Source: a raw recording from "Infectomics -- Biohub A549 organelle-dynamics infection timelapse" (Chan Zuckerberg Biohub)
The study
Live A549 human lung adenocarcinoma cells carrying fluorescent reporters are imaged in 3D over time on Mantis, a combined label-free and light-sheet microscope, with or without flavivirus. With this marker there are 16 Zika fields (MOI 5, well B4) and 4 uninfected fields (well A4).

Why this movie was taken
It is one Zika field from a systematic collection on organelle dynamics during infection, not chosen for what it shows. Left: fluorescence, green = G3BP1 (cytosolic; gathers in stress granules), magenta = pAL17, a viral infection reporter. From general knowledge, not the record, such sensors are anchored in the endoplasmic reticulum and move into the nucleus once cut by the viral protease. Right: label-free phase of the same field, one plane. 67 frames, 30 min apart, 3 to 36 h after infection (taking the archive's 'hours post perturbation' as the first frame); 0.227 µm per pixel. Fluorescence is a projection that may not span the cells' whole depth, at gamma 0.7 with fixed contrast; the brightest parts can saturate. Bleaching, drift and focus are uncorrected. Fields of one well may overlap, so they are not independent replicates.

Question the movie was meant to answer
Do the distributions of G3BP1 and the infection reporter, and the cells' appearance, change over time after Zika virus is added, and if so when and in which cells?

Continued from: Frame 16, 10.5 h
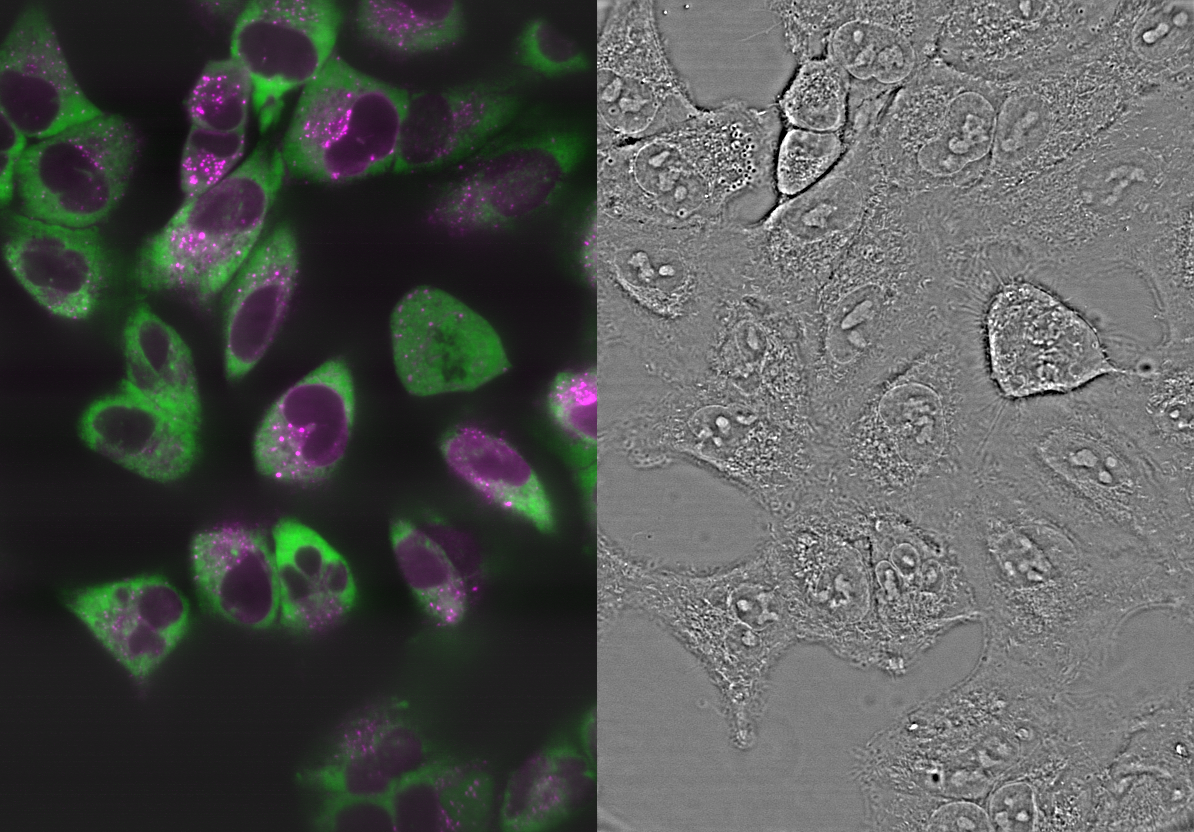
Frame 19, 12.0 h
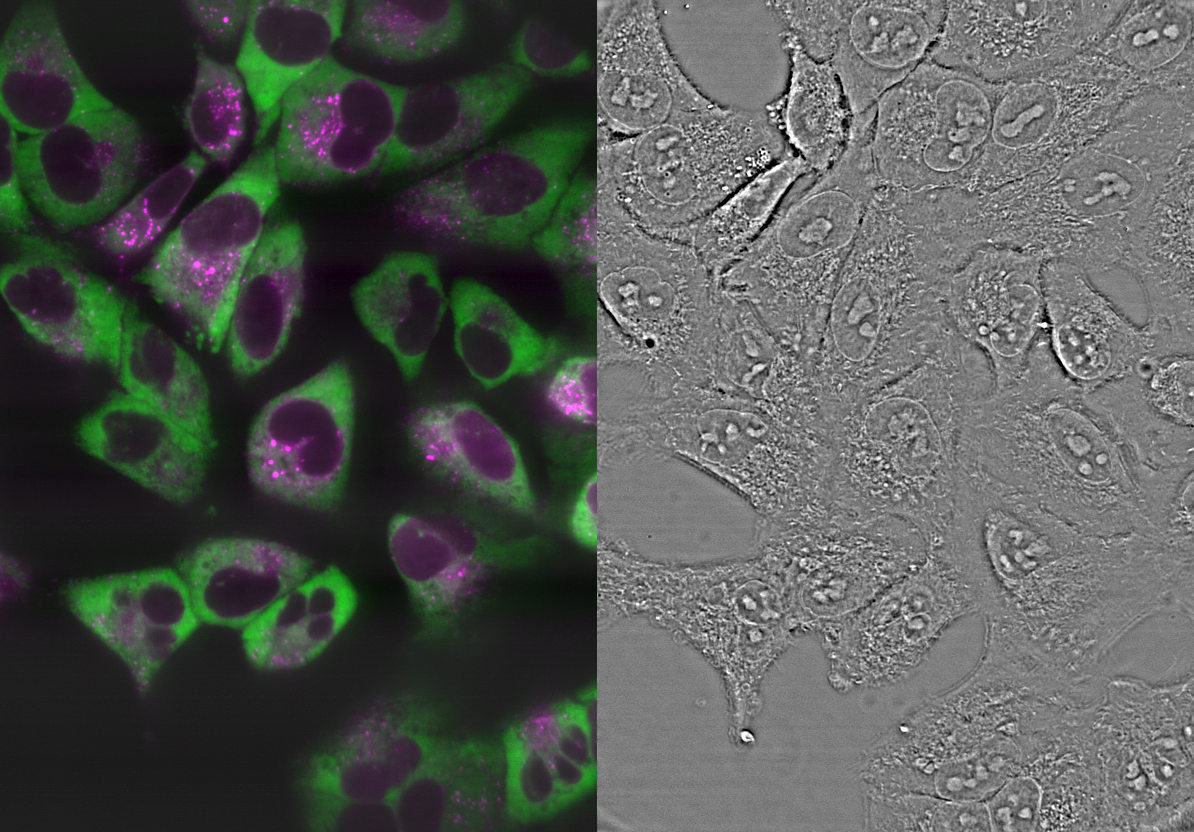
The G3BP1-rich mitotic cell completes division, moving from condensed chromosomes to two interphase-like daughters within 90 minutes. By 11 h it has split into two irregular bodies with knobbly edges, probably blebbing as cytokinesis ends. By 11.5 h each excludes G3BP1 from a nucleus again, so the envelopes have re-formed, and by 12 h both are spreading. One daughter's nucleus is deeply indented or lobed, as expected if its chromatin has not yet rounded into a smooth nucleus.

The slow daughter pair finally lengthens and pulls apart, the lower one becoming slender. Its long delay was therefore reversible.

The compact cell with pAL17 in its nucleus re-spreads by 12 h, gathering puncta on one side. Its nuclear signal does not build up, which again favours shape or sampled depth over cleavage. A few G3BP1 dots lie along the margin of a pAL17-rich cell near the centre, more likely blebs or shed cytoplasm than stress granules. Infection remains undetected.

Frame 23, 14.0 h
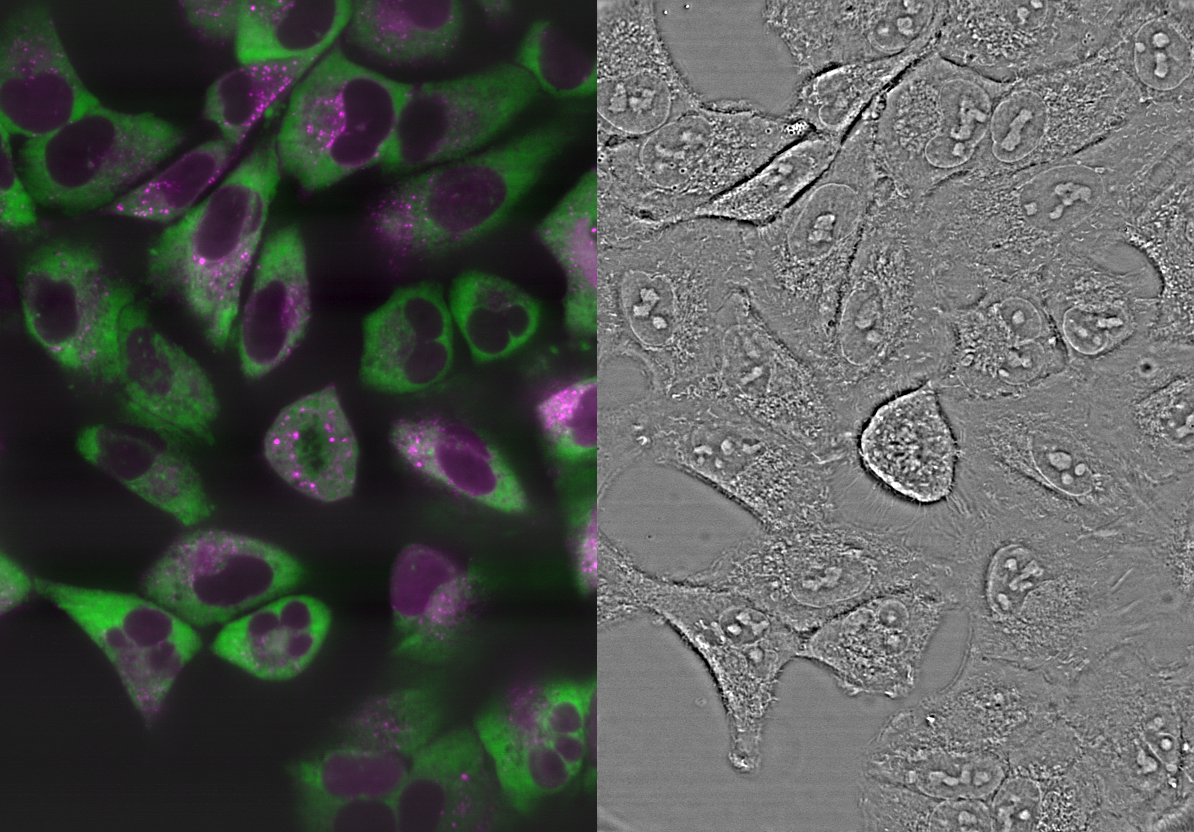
The cell carrying the largest pAL17 bodies has entered mitosis, and its nuclear envelope shows the approach. A pAL17-lined indentation that it has carried for hours deepens, and by 13.5 h a thin pAL17 line crosses the nucleus while the nucleoli fade. If pAL17 is ER-anchored, this line is probably a fold of the nuclear envelope; in other cells, centrosomal microtubules and dynein pull such folds in before the envelope breaks. By 14 h the cell has rounded on retraction fibres, G3BP1 has entered the nuclear space around an irregular patch, most likely condensed chromosomes, and the pAL17 bodies have dispersed around it.

The G3BP1-rich daughters stay in interphase, but their nuclei become more lobed, even the one that was nearly round. This corrects my suggestion that lobing was just unfinished rounding; uneven chromosome segregation or cytoskeletal pressure could explain it.

The slow upper daughter finally elongates. The once-contracted cell's nuclear pAL17 edges up by about a tenth between 12 and 14 h, while its narrow neighbour's stays level; that is still too small to call cleavage, and no stress granules form.

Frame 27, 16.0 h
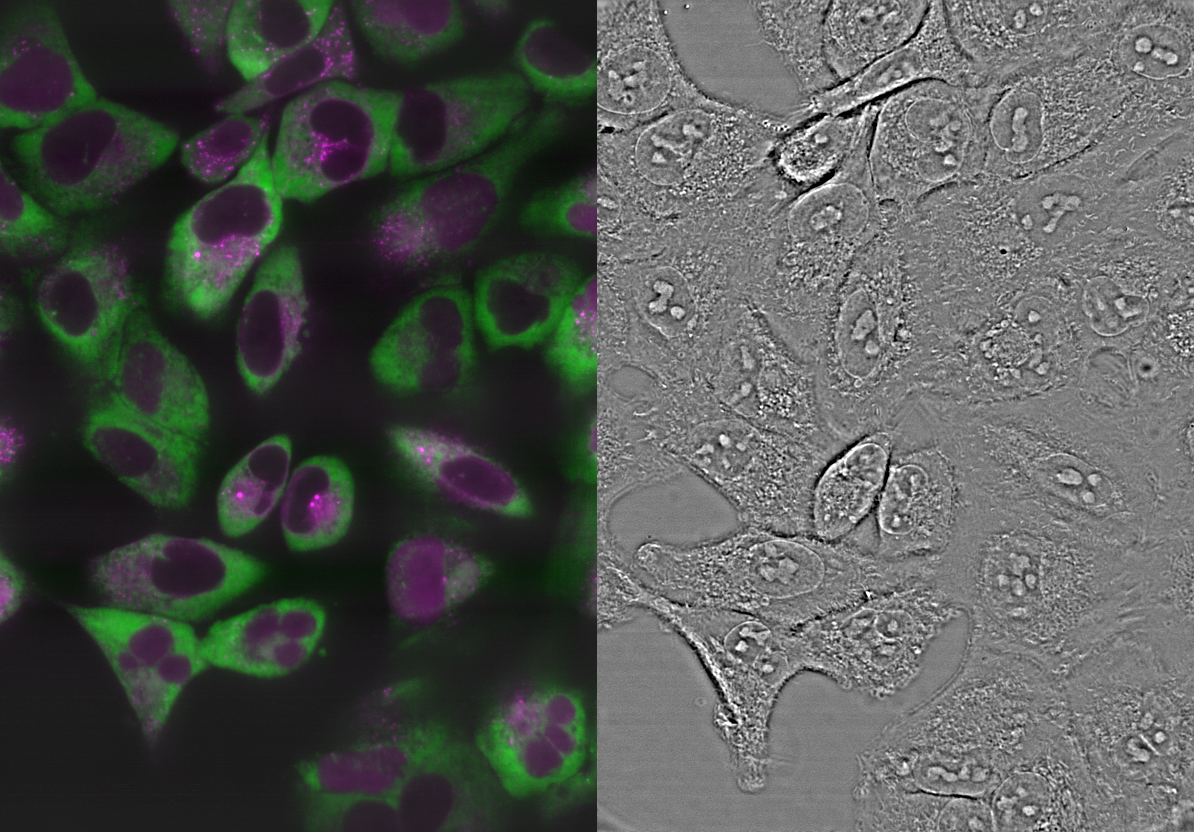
The infection reporter now rises steadily in a few nuclei, the first likely sign of viral protease. In the once-contracted cell, nuclear pAL17 climbs to about a third above its 12 h level by 16 h, and a cell near the lower edge brightens by as much, while the nucleus of the narrow neighbour fades, so a field-wide imaging change is unlikely. As the first cell's puncta thin, a smooth patch of pAL17 and G3BP1 forms beside its nucleus and presses it flat. In other work, flaviviruses gather ER into such perinuclear replication compartments [PMC10754076]; here that identity is a guess, and sampled depth may add to the change.

The cell with the largest pAL17 bodies completes mitosis, so neither that load nor Zika exposure has stopped it dividing. At 14.5 h it is a sphere with a compact G3BP1-free bar, probably metaphase chromosomes; by 15 h it is two daughters with small curved nuclei, which enlarge by 16 h. Inherited pAL17 bodies gather in the hollow of each nucleus, probably drawn to the centrosome by dynein.

A line like the earlier nuclear fold crosses another nucleus near the top at 15 h, then disappears without mitosis, so such folds alone do not predict division. G3BP1 forms no clear stress granules.

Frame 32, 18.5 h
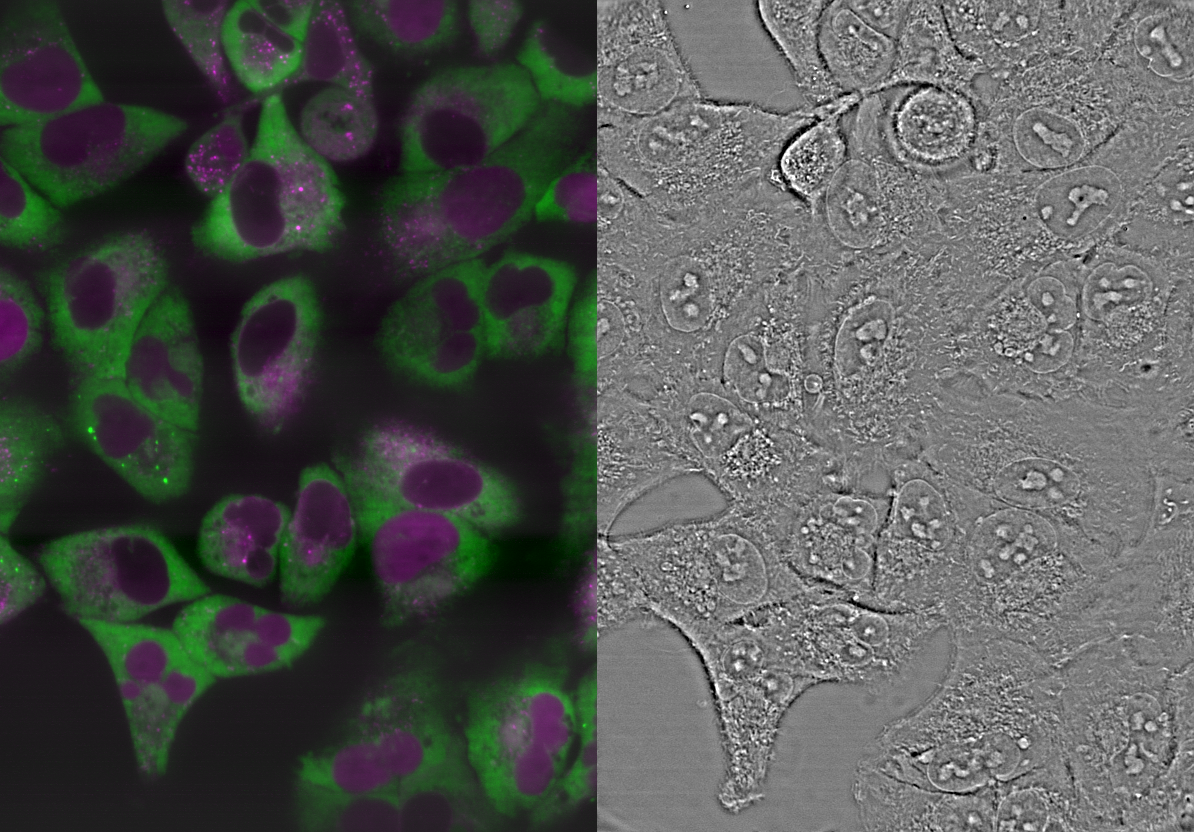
A G3BP1 stress-granule response now appears for the first time, in a small minority of cells. The lowest cell of the left-hand trio is diffuse at 17 h, has a few tiny foci at 17.5 h, many by 18 h, and fewer, brighter ones at 18.5 h. This suits rapid condensation on stalled mRNA followed by fusion. A cell at the left border also gains foci, while a few in a lower-right cell at 17 h soon fade. Viral double-stranded RNA activating PKR could stall translation; in other work on A549 cells only about a tenth of Zika-infected cells held stress granules at 24 h [PMC10830107]. The trio cell's dim nucleus gains pAL17 modestly between 15.5 and 17.5 h, just before its foci, so infection is possible there, although its depth also shifts. The once-contracted cell, now beside the recently divided pair, carries its nuclear rise to about 60% above its 12 h level without foci, so the reporter and stress granules need not come together.

Near the top, a cell with a pAL17-lined nuclear cleft rounds abruptly at 18 h around an irregular G3BP1-free patch, most likely entering mitosis; it is not the nucleus that carried the line at 15 h. Its upper neighbour lets G3BP1 into the nuclear space at 16.5 to 17 h and is two nucleated cells by 18.5 h, so it has divided.

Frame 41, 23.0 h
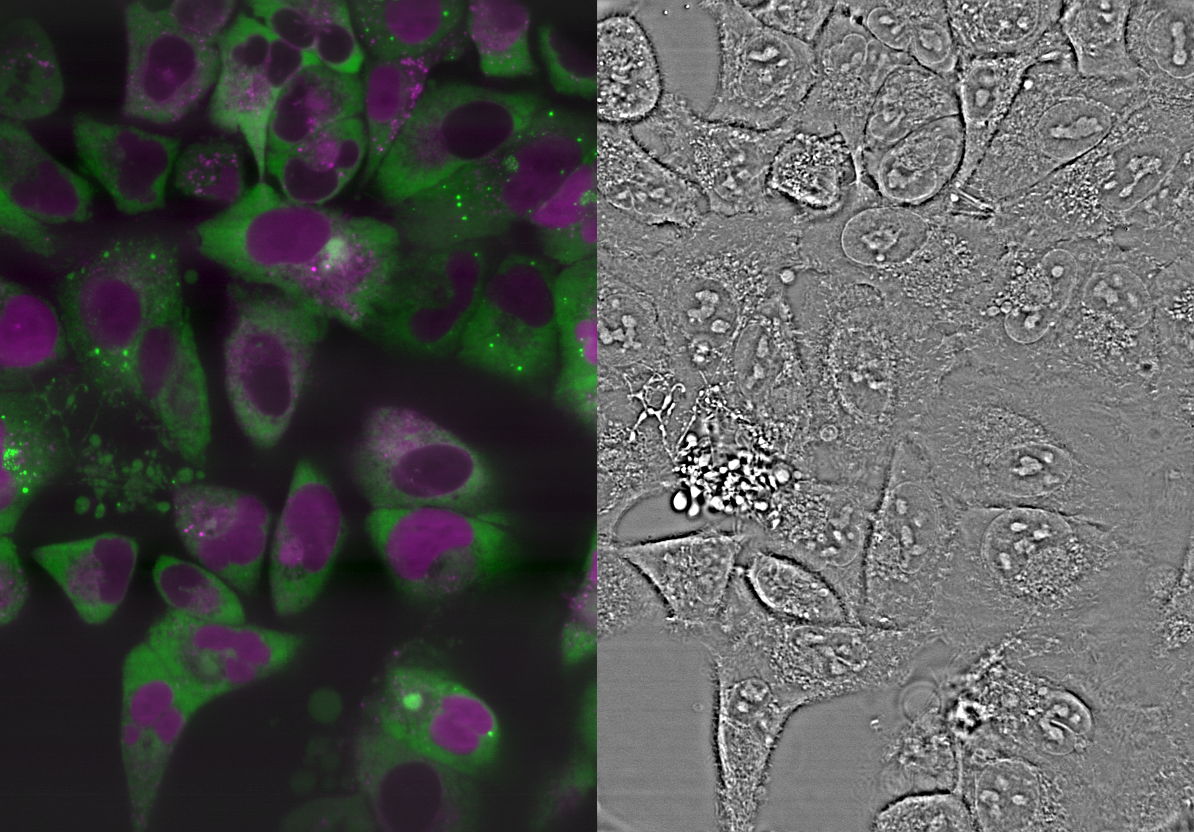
The infection reporter now makes viral protease activity likely in more cells. Above the field's centre, a cell whose nucleus was dark in pAL17 through 20 h becomes about twice as rich by 22 to 23 h, while a G3BP1 patch builds beside it among pAL17 signal. The patch could be a viral replication zone or an aggregate. The uppermost trio cell's nucleus brightens from about 19 h, before G3BP1 foci appear around it at 22.5 h. Some neighbouring nuclei stay dark, which argues against a field-wide imaging change.

G3BP1 foci spread to right-hand cells and persist at the left border, but the lowest trio cell loses them by 20 h and by 21 h is a cluster of blebs. Another cell near the lower edge retracts at 19.5 h and blebs apart by 20 h. Both look apoptotic. Nuclear pAL17 had risen before each death, modestly in the trio cell and by more than half since 12 h in the lower one, so viral injury is plausible in both, though not proven.

Division continues: an upper-left cell and one below the trio round up, and each yields two spreading daughters by 23 h. The cell that rounded near the top at 18 h also becomes two cells by 21.5 h, more slowly than the earlier mitoses, and both daughters have lobed nuclei.

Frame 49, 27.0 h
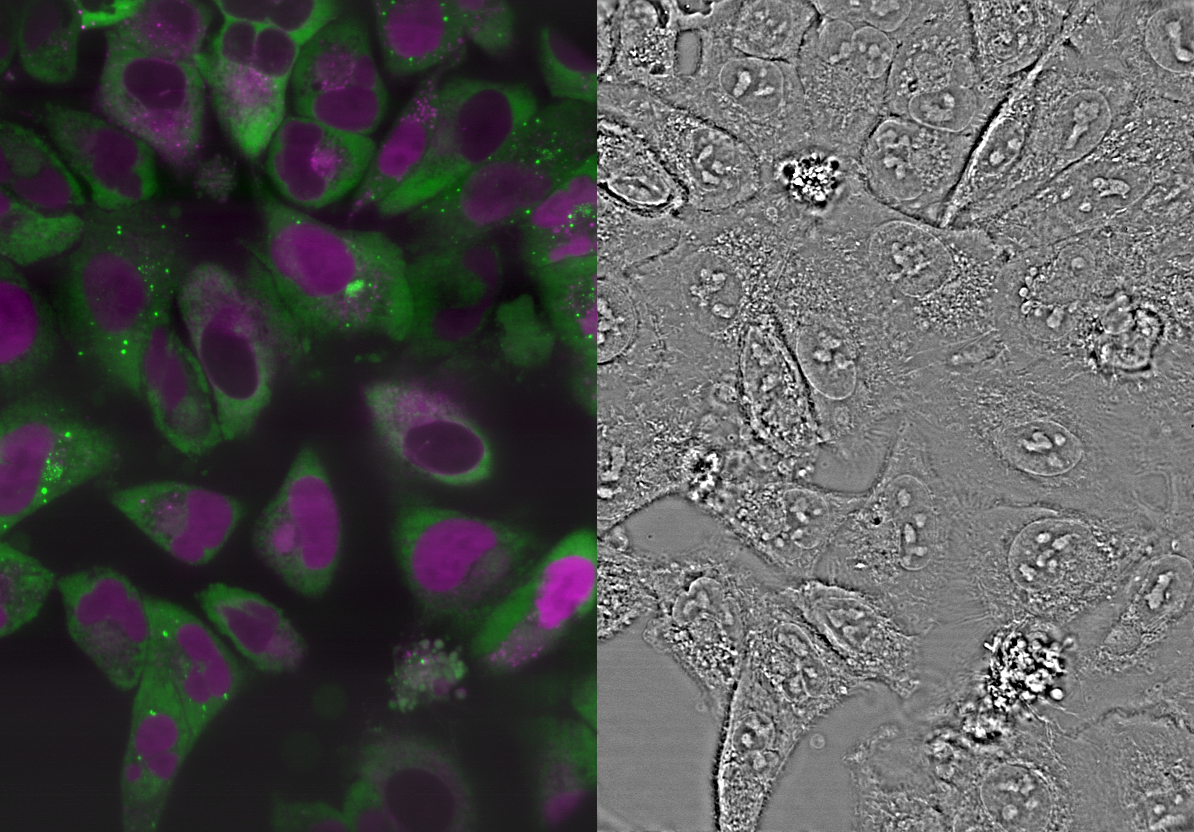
Cell death now reaches a cell whose reporter and G3BP1 had both changed. The lower-right cell with a lobed, pAL17-rich nucleus holds a large juxtanuclear G3BP1 body that brightens to 23.5 h, becomes smaller and irregular by 24.5 h and is faint by 25.5 h. The cell blebs at 26 h and is a cluster of fragments by 26.5 h, probably apoptotic. This strengthens a link between likely protease activity and death without proving cause. A foci-bearing cell near the right border also fragments by 25.5 h, and a compact upper cell by 24.5 h, both without a strong nuclear pAL17 rise first.

Above the field's centre, the pAL17-rich cell survives while its diffuse G3BP1 patch condenses into a compact body. G3BP1 has been found with Zika replication sites in one cell line [PMC6613768], but in A549 cells Zika RNA was depleted from stress granules and G3BP1 did not enrich at replication sites [PMC10830107], so an aggregate or atypical granule is as likely. The lower-left multinucleate cell gains scattered foci by 24.5 h, more like stress granules. At the upper left edge, a rounded cell opens its first few G3BP1-free vacuoles at 26.5 h.

Responses remain uneven: one central-right cell keeps pAL17 in the cytoplasm and a dark nucleus, while the brightest nucleus, in a cell entering from the right, has no clear foci.

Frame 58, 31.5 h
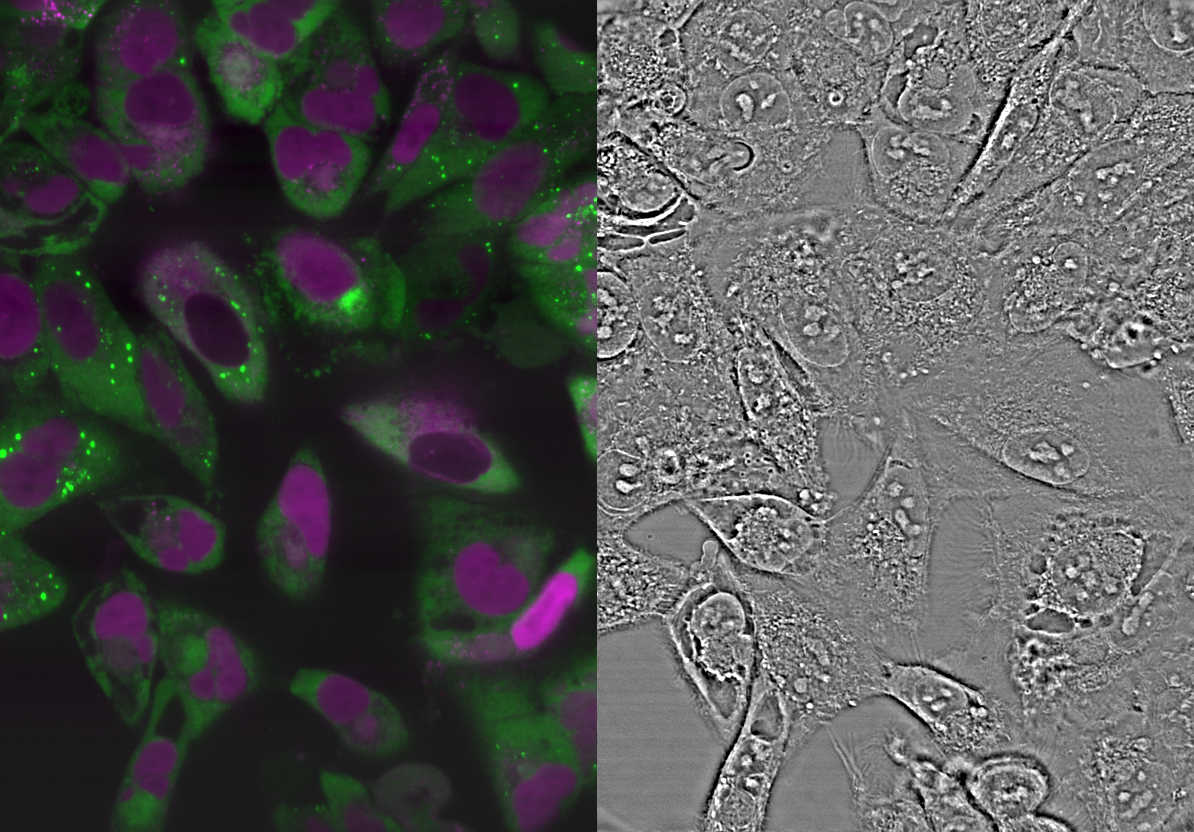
Several cells now develop large cytoplasmic vacuoles, a response that suggests late infection injury. The upper-left edge cell, with only a dim pAL17 nucleus, is a lattice of clear spaces by 28 h and is drawn into strands by 29 h. From 29 h, G3BP1-free spaces open in the right-hand cell with the bean-shaped nucleus, the once-contracted cell whose reporter rose first. They flank a nucleus in the elongated lower-left cell at 30 to 31 h. By 31.5 h they also surround the pAL17-rich nucleus of the left daughter of the cell that carried the largest pAL17 bodies, with matching clear spaces in phase; the uppermost trio cell has foci but no such vacuoles. In other work, Zika drives ER-derived vacuolation and paraptosis-like death [PMC6971992]; that fits here, but the vacuole membranes are not labelled.

Stress granules probably also form in a cell left of centre with a dark nucleus. Its G3BP1 is diffuse at 31 h but gathers into many foci by 31.5 h without a pAL17 rise, so this stress may not need detectable protease activity. Foci also enlarge at the left border.

The pAL17-rich cell above centre keeps its large G3BP1 body, unlike short-lived granules, while its surrounding cytoplasm contracts. The lower-right bleb cluster collapses by 28 h, probably breaking down after apoptosis. The central-right cell still keeps pAL17 out of its nucleus, so responses remain uneven.

